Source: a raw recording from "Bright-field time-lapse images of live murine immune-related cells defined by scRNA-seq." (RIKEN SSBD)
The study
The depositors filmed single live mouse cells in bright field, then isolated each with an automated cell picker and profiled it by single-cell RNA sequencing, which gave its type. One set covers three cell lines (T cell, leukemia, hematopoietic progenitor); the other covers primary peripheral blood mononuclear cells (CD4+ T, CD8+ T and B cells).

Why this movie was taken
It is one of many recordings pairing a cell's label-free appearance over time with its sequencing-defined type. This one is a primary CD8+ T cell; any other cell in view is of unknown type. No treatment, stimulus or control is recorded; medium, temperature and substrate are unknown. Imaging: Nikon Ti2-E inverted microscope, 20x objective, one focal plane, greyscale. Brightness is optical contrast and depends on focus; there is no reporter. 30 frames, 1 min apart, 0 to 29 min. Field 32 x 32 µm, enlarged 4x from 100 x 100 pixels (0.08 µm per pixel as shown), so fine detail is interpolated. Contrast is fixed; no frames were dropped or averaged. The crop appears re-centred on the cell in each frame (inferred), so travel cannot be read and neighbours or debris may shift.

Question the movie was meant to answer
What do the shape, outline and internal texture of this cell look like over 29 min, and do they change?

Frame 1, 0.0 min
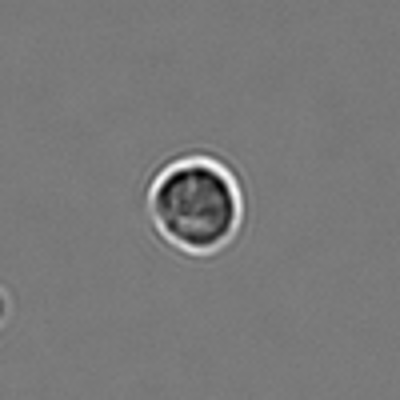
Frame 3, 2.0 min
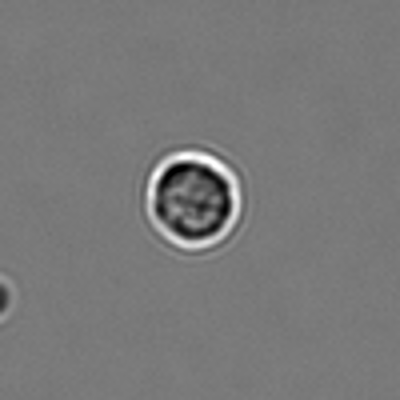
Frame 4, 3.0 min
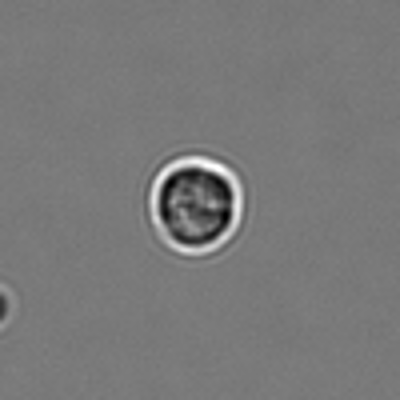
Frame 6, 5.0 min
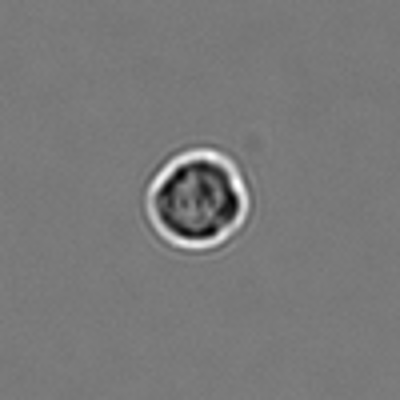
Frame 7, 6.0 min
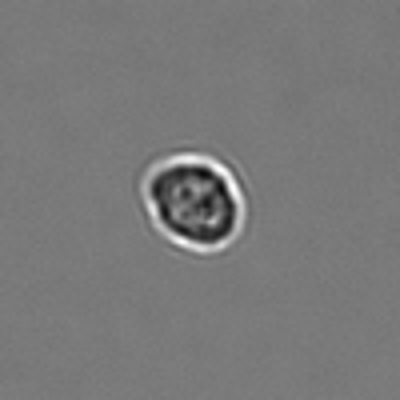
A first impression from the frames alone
Lobes last about as long as thermal rotation would take to reorient a free cell of this size. Seen: the interior turns by about 25° (14-15 min) and about 45° the other way (19-20 min). In many other minutes the internal landmarks are lost, and lobes appear and fade over about 2 min. Established physics, my own estimate: a free sphere of about 3.5 µm radius in a water-like medium has a rotational diffusion coefficient near 0.004 rad²/s. That is roughly 35-40° rms per axis per minute, with orientation memory of about 2 min. Nearby surfaces or a more viscous medium would slow it. Inference: Brownian rotation alone could produce turns of this size and in both directions, without active spinning or steady flow. It would also mean the cell is not firmly attached. More importantly, a slightly irregular cell of fixed shape would seem to form and lose lobes on this same time scale, so rigid rotation is the null model that any remodelling claim must beat. The earlier notes treated turning qualitatively and did not compare the two time scales.

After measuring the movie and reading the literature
Tumbling or reshaping: this movie cannot tell
One mouse T cell turns visibly in a few of 29 one-minute steps and changes outline mildly, but neither its outline nor these frames can show whether it tumbles with a fixed shape or truly reshapes.

What would settle this comes first. Frames seconds apart, fixed cells or beads in the same wells, or 3D imaging are not available, and the one decisive test that could be run, fitting a fixed 3D body to all outlines, turned out unable to decide.

Seen: the interior of this one CD8+ cell turns in 5 of 29 intervals, including the reader's two (+27° at 14-15 min, -45° at 19-20 min); in the other 24 no angle can be read. Interior and outline turn together in only 1 of the 5.

The reader's time-scale match needs correcting. Two minutes is the memory of a polar direction; a two-lobed outline forgets its orientation in about 39 s. Lobes do not demonstrably last 2 min: outline correlation after a minute is 0.22 (0.01-0.45), and 8 of 17 bulges persist, which is chance. Prediction (0.21) and measurement agree, but any process faster than one frame per minute could look the same. A rim signal expected to correlate at 0.60 gives 0.34.

The fixed-body test: one body fits 30 outlines to 0.036-0.038 µm. So do bodies fitted to simulated deforming cells (8 of 8). The larger residuals of the other cells, which I first read as failure, are what truly rigid bodies of their amplitude would leave in this fit. The narrow width stays nearly constant as the long one varies, as in a turning elongated body, but a visibly deforming B cell also shows a slope near 0. So a fixed shape is neither refuted nor supported.

Travel: the background pattern registers in 29 of 29 steps and suggests drift of about 4 µm/min with scatter of about 1.6 µm per axis. Debris confirms the pattern only for the first 4 steps, where the cell hardly drifts. Stage drift afterwards is not excluded, and the motion along x is not simple diffusion.

Could handling of the data produce it? A single plane through a 3D cell makes turning, deformation and defocus look alike. Re-centring removes travel. The 4x enlargement from 0.32 µm pixels means that differences of 0.03-0.07 µm are far below one original pixel. One-minute sampling hides faster motion. Re-centring and enlargement do not create the large interior turns.

The reader's caution stands as logic: lobing alone does not prove remodelling in this cell. The physics is textbook, and rotation tracking of rolling cells is published (PMC5349612). Thermal cause and fixed shape remain untested, and four of five other cells plainly deform.

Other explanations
1. Fixed-shape thermal tumbling alone: about 25%. For: size of turns, mode 2 and 3 correlations, near-constant narrow width. Against: interior/outline disagreement in 4 of 5 turns, rim memory too short. Sideways scatter (D about 0.02 µm²/s, 0.29 of free) is what a near-wall cell could show, but the one-third wall factor is assumed, and detrended MSD along x grows faster than linearly (4.4, 12.7, 35, 61 µm² at 1, 2, 4, 8 min), so the motion is not simple diffusion; the 4 debris-checked steps are smaller than thermal (0.50, 0.94 against 1.67).
2. Active remodelling without much rotation: about 15%. For: outline memory at the sampling limit, deformation plain in 4 of 5 other cells. Against: 14-15 min, where interior and outline turn together.
3. Drift-driven rolling: about 7%. For: apparent drift 4 µm/min could turn a 3.5 µm cell by up to about 65°/min. Against: step size does not predict outline change (Spearman -0.16 to -0.21, p 0.28-0.42); the drift may be the stage.
4. Focus or edge artefact as main source: about 3%. Inner edge and ring ridge agree (mode correlation 0.89-0.99), but both come from the same optical plane, so this limits noise rather than defocus.

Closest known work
PMC5349612 (the only paper opened): label-free tracking of single leukemia cells' rotation while rolling on P-selectin under shear. Same: whole-cell rotation read from spots and separated from translation. Different: driven, adhesive rolling at 30 fps about a known axis; no thermal tumbling and no test of apparent lobes. What is left as new is only the question whether minute-scale outline change in resting blood lymphocytes is tumbling, which this movie does not answer.
Abstract only, not opened: PMC5323858 (suspended cells turned by dielectrophoresis for tomography), PMC12521481 (holo-tomographic flow cytometry of leukemia blasts), PMC5899089 (tomography of a free-floating cell).
Thermal rotational diffusion is textbook physics. My search was small and matched titles and abstracts only.

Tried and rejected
- Claim in my first draft that the other cells fail the fixed-body fit (0.08-0.11 µm): withdrawn. Truly rigid simulated bodies of their size leave 0.064-0.115 µm because the orientation grid is coarse.
- Claim that the fit supports rigidity in the main cell: withdrawn. Deforming simulations fit as well; at l=4, 13 of 15 pairing-preserving surrogates and 3 of 18 independent ones fit at least as well. The early 0 of 12 did not hold.
- Deforming plate4_32 beats all 8 of its own independent surrogates, and its unexplained fraction (2.0-2.2%) is below the main cell's (3.0%): the surrogate test does not detect deformation.
- Width slope as a rigidity test: plate4_32 -0.29, but B cell plate5_30 +0.20 and CD4+ plate8_10 +0.83.
- One faint-rim sector in 21 of 30 frames as a persistent pole: a fixed optical asymmetry of the rim is larger than its variation (0.091 against 0.068).
- 'Not anchored' from net travel: debris checks only 4 steps, before most of the drift.
- Outer-edge tracing spiked, replaced. Spot tracking in plate5_30 caught the cell's own rim.
- Drift series do not correlate in the 5 movie pairs tested, so a shared stage drift is neither shown nor excluded.

